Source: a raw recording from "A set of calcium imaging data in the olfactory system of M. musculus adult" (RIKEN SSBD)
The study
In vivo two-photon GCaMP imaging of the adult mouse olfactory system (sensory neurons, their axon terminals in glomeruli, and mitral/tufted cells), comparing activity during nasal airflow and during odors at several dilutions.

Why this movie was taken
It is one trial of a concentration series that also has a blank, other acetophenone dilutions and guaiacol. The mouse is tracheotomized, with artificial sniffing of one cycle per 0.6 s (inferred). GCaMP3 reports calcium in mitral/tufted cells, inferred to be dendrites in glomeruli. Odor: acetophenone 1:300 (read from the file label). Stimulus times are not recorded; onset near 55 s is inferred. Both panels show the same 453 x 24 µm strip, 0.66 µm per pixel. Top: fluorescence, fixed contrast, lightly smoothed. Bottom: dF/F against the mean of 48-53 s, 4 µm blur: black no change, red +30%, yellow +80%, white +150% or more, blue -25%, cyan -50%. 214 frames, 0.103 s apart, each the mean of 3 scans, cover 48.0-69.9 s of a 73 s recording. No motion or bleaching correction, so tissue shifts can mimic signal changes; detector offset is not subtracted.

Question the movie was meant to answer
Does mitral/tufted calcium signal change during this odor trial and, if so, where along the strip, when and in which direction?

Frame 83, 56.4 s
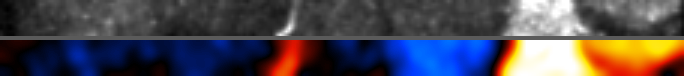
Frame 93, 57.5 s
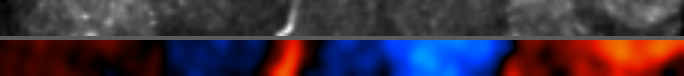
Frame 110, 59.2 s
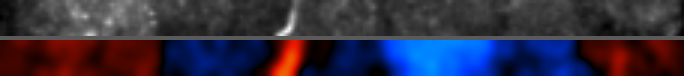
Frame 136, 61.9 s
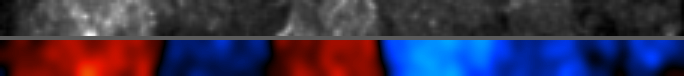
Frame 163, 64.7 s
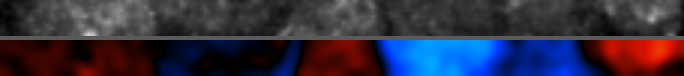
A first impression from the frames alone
Suppression outlives the odor excitation by at least 8 s and abolishes the sniff rhythm. Seen: this patch falls below baseline at 55.5 s, reaches about -30% by 56.4 s and about -36% later, and is unchanged at 69.9 s. Its bright grains fade until it no longer stands out. Excitation elsewhere ends by about 61.4 s. Inference: much of its resting fluorescence was activity-driven, and detector offset, if not zero, would make the true fall larger. A maintained state with no recovery slope is hard to explain by brief synaptic inhibition alone; silenced sensory axons, long GABA-B or neuromodulatory inhibition, or a self-sustaining low-activity state are possible.

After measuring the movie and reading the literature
Odor silences one glomerulus long after it ends
In one mouse, after each of four short odor trials, a smell-processing unit that normally pulses with every sniff dimmed and almost stopped pulsing until the end of the clip (about 8 s after the odor seems to end), while its neighbor kept pulsing; the cause was not tested.

What needs saying first: the cause cannot be tested here. No movie available shows sensory terminals, glutamate, drugs or a reference dye, and the clip ends before recovery.

What is seen: before odor, glomerulus G4 is the brightest in the strip and pulses with each artificial sniff, by about 19% of its mean. At 55.2 s it gives a last normal-sized pulse, then fades to 31% below baseline by 58-61 s and 36% below at 68-70 s. The pulse falls to about 1% of the mean and the level is flat from 64 s. The first reader's observation is right.

It is not movement: G4's grains stay put and lose two thirds of their contrast, while adjacent G3 keeps pulsing. Averaging three scans cannot erase a 0.6 s rhythm in one patch only, and G4 is not clipped to black.

In 4 of 4 odor trials G4's late rhythm is 2-5% of baseline; in the one blank it is 86%. Guaiacol first excites G4, by up to 147%; acetophenone silences it almost directly. G5 shows a weaker version (6-24%), with a recovery slope after guaiacol (+0.015 per s). Excitation does not predict silence (Spearman -0.09). Each trial opens with G4 bright, so the state seems reversible; that is inferred.

Against a simple 'off' state: small residual rhythms remain, and G4 slopes in the other odor trials are slightly positive. The fall is smaller at 1:8100 (-28%) than at 1:300 (-36%). G2, my example of ordinary recovering suppression, regained only 57% after acetophenone 1:100. The blank excites G4, and its baseline is brighter throughout, so it is an imperfect control.

Cause, inferred: I favor lost sensory drive, at about even odds. Suppressed mitral/tufted calcium usually accompanies suppressed glutamate, although in anesthetized mice calcium suppression was the more frequent; long habituation has been traced to the nose, but suppressed input glomeruli were rare elsewhere. Slow inhibition in the bulb is a strong rival: other regions are active whenever G4 falls silent. Lingering odor is less likely.

The first reader was partly wrong that excitation elsewhere ends by 61.4 s: G3 rises after it.

The nearest paper opened, PMC8059884, already shows glomerular suppression with reduced input. What is left is the duration and the missing sniff rhythm, in one glomerulus of one mouse, and the probable source paper, unread, may already plot it. Imaging this glomerulus's sensory terminals past 70 s would decide.

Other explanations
1) Lateral or feedforward inhibition in the bulb, including slow GABA-B or dopamine, about 0.35. FOR: other regions are strongly excited at onset in every odor trial; published M/T suppression grows with excitation (abstract); the anesthetized data in a check. AGAINST: the silence outlasts the onset excitation; G5, the strongest responder to acetophenone, ends similarly; under guaiacol G5 is weakly active while G4 falls. That last point does not exclude inhibition from G1, G3 or the bright process, which are active then.

2) Intrinsic mitral/tufted low-activity state, about 0.07. FOR: flat floor. AGAINST: the whole patch changes together (median pixel ratio 0.43, 5-95% 0.36-0.53).

3) Odor lingering in the nose as sole cause, about 0.06. FOR: stimulus times unknown. AGAINST: late rhythm is 2%, 2% and 4% at 1:100, 1:300 and 1:8100, and other regions switch near 61.5 s. But the late fall is smaller at 1:8100 (-28%) than at 1:300 (-36%) or 1:100 (-34%), so some dose dependence remains.

4) Motion, focus, bleaching or display, about 0.02. Each frame averages 3 scans at 0.103 s, which resolves a 0.6 s rhythm and cannot erase it in one patch only. The 4 um blur could mix edges, but the gray-panel region sits inside the patch and shows the same. G4 stays well above display black (0.13), so clipping cannot hide the rhythm. Missing offset subtraction changes the size, not the loss. The excerpt stops at 69.9 of 73 s, so it limits the duration claim.

Rejected rule: more excitation, more later silence (Spearman -0.09, p 0.63, 28 non-independent region-odor pairs).

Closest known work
Nearest opened: PMC8059884. Dual glutamate/calcium imaging; suppressed M/T calcium usually matches suppressed glutamate, attributed to OSN adaptation, receptor inhibition or loss of external tufted drive. Same: glomerulus-specific drop below baseline. Differs: its suppression window closes 500 ms after offset, and I saw no passage on rhythm loss many seconds later. LEFT AS NEW: only that near-loss of the no-odor sniff rhythm lasts about 8 s past the apparent odor end in one glomerulus while a neighbor keeps it.

PMC4585128 (opened): evoked glomerular M/T responses reduced for minutes after 30 s odor, peripheral origin. Differs: not resting level or rhythm.

PMC8474650 (opened): 9/500 output glomeruli suppressed, 2/500 off-increase then suppression. Differs: no lasting rhythm loss in passages read.

PMC11908152 (opened): suppression grows with excitation; about concentration, not persistence.

PMC13116878 (opened): resting activity depends partly on airflow and OSN spiking; no odor aftereffect in passages read.

PMC6597857 (opened): inhalation-linked suppression is rare under artificial inhalation. PMC7378796 (opened): sniff locking without odor. PMC7335155 (opened): antagonism in OSNs.

PMC3610170, PMC4219419, PMC4672005, PMC5719977 (opened): no match in passages read.

Not openable: PMC3761593 (odor afterimage) and PMC6666444 (peripheral adaptation). Inagaki 2020 known only from citation.

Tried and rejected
Motion or focus shift: rejected. Bleaching: rejected by blank, neighbors and abrupt onset. Duplicate frames or saturation: none that matter. Prior excitation predicting silence: no correlation. Simple odor-locked inhibition: G2 shows that form and regains 1.04, 1.39 and 1.06 of its rhythm in three odor trials, but only 0.57 after acetophenone 1:100. Mechanical pulsation as G4's rhythm: unlikely, since G3 keeps pulsing.

Unexplained: the blank's baseline is brighter everywhere (G2 0.226 against 0.138-0.152), so it is not a perfectly matched control. The regions and the below-0.3 cut for 'silent' were chosen after viewing; G6 at 1:8100 (0.35) is an intermediate case.

Could not be run: sensory input imaging, drugs, reference dye, time to recovery, repeats of one condition, other mice.

